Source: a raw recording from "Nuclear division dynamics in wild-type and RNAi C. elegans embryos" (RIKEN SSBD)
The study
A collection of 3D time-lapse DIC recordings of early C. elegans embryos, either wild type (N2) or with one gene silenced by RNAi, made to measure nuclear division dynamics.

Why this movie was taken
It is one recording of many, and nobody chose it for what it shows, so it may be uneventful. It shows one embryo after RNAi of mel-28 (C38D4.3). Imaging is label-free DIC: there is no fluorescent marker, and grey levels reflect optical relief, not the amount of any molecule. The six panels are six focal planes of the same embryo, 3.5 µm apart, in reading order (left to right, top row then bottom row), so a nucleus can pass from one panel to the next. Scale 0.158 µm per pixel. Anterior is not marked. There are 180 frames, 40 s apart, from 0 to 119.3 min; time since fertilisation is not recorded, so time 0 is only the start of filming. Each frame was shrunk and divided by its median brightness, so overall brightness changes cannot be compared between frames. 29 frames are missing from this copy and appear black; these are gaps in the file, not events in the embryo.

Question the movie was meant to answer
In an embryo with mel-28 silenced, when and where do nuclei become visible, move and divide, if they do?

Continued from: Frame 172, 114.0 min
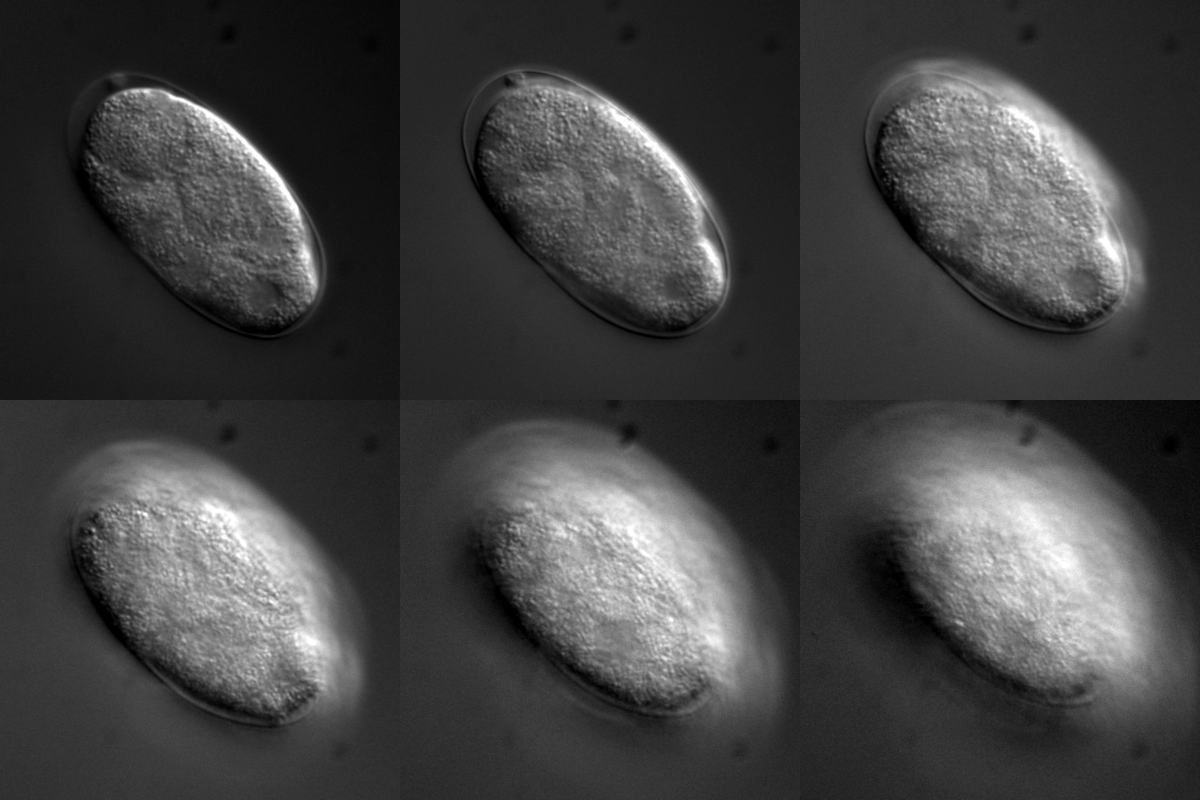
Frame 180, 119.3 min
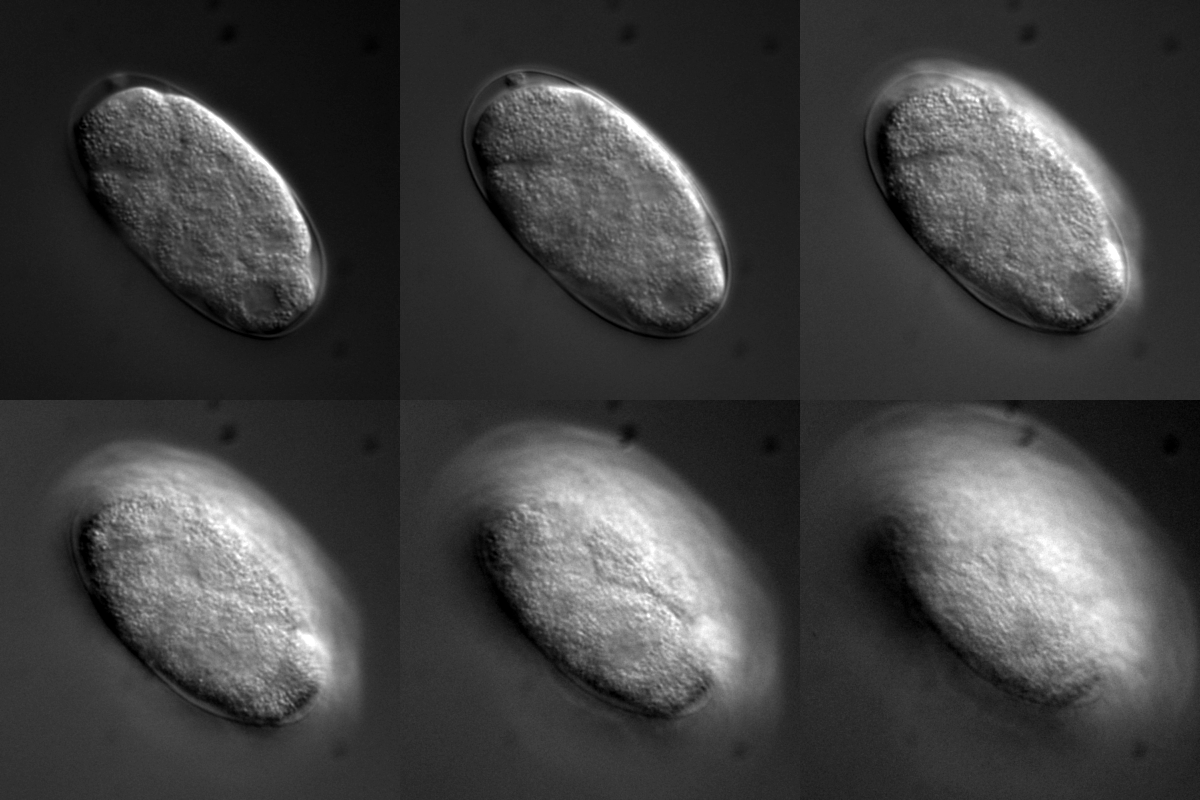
The AB-derived cells are rounding again, probably with another rise in mitotic cortical tension about 20 min after the anterior cells' episode near 94 min. From 114.6 to 116.0 min the border behind the anterior cell sharpens into a cleft from the ventral flank, and it persists through three planes to 119.3 min. The anterior cell's soft clearing fades meanwhile, as it would if a poor nucleus or aster dispersed, and a small dorsal-anterior notch opens by the end. No new division is proven.

Deeper, a long curved border strengthens from 114.6 min above a ventral-posterior cell, probably EMS or a descendant, that holds a broad round clearing, a possible second nucleus. The nucleus at the posterior tip stays crisp through the upper three planes and remains smaller than the one that dissolved near 92-94 min. About 20 min after it reappeared it shows no sign of breaking down, so this cell's long interphase, with slow import, seems to be repeating.

Filming ends with a few large, recognisable cells, whereas a wild-type embryo this long after first cleavage normally has over two dozen. Mitotic-like episodes thus seem to continue in the AB lineage and probably occurred once in P2, but productive division and nuclear rebuilding largely fail.

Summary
The zygote polarises its actomyosin cortex and cleaves on schedule-like cues, while nuclear rebuilding largely fails, probably because envelopes lacking MEL-28 gain few pores and import little protein. The cortex ruffles, then makes a pseudocleavage constriction that is deep at about 5-9 min and relaxed by 11 min. A small clearing, probably a poorly swollen maternal pronucleus, is visible near the anterior end from about 6.7 min and runs posteriorly at 9-11 min. The zygote cleaves unequally from about 22-23 min into AB and P1, showing no crisp nucleus in either cell at 37.3 min. AB cleaves from about 39-40 min; P1 follows only at about 47-48 min. Afterwards the AB-derived cells round, notch and relax near 57, 76, 94 and 115 min, with a dorsal cell doing so near 99-104 min, but I cannot prove any completed division. A posterior cell, probably P2, slowly grows a nucleus from about 71 min. It loses that nucleus in every plane at about 92-94 min, dents at its tip, and rebuilds a smaller one from about 99 min, which lasts to 119.3 min. The embryo ends with few recognisable cells, so cortical and cell-cycle activity outlasts productive division.

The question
The movie answers this partly. Nuclei are mostly invisible: only a faint clearing moves between 6.7 and 12 min, and no convincing nucleus fills AB or P1 at 37.3 min. The clearest nucleus appears late, in the posterior cell, from about 71 min; it is about 7 µm wide at 86.6 min and dissolves at about 92-94 min. A smaller nucleus forms at the posterior tip from about 99 min. This is the best evidence for a nuclear cycle, but chromosomes are not seen and cleavage is unproven. A deeper ventral-posterior cell probably holds another nucleus at about 99-110 min. Other soft clearings could be nuclei or asters. Nuclear division is never seen directly; it can only be inferred from cleavages at about 22-23, 39-40 and 47-48 min, and from this breakdown and return. Missing frames, overlapping cells and the lack of a chromatin marker leave later divisions unresolved.

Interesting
1. P1's furrow trails AB's by about 8 min, against 2-3 min in wild type. Embryos with a truncated MEL-28 show a similar delay, about 7 min, and depleting the checkpoint kinase ATL-1 shortens it only partly (PMC4920428). A replication or DNA-damage checkpoint acting more strongly in P1 is therefore a good candidate, probably with another contribution. I am fairly sure of the delay, unsure of its cause here. Co-depleting ATL-1 or a spindle-checkpoint protein in full knockdown would show the share of each.

2. Probable P2 builds, dissolves and rebuilds a nucleus where faster-cycling cells fail. A long interphase may let sparse pores import enough protein, or residual MEL-28 may be unequally inherited. Loss from every plane is well supported; mitosis as its cause is likely, since another embryo with this RNAi loses P2's nucleus in the same way and then forms two. The cell's identity after 94 min and whether it cleaved are not settled. An import reporter, labelled histone and tagged MEL-28 would separate these, as would slowing AB's cycle.

3. AB-derived cells contract roughly every 17-20 min without proven cleavage. A cell-cycle oscillator may keep driving the cortex while trapped chromatin or weak midzones make furrows regress; furrow regression and nuclei trapped in furrows are reported in embryos with mutant MEL-28 (PMC4920428). I am moderately sure of repeated episodes, less of their regularity, and unsure of regression. Membrane, histone and tubulin markers imaged together would show whether furrows regress and spindles form.

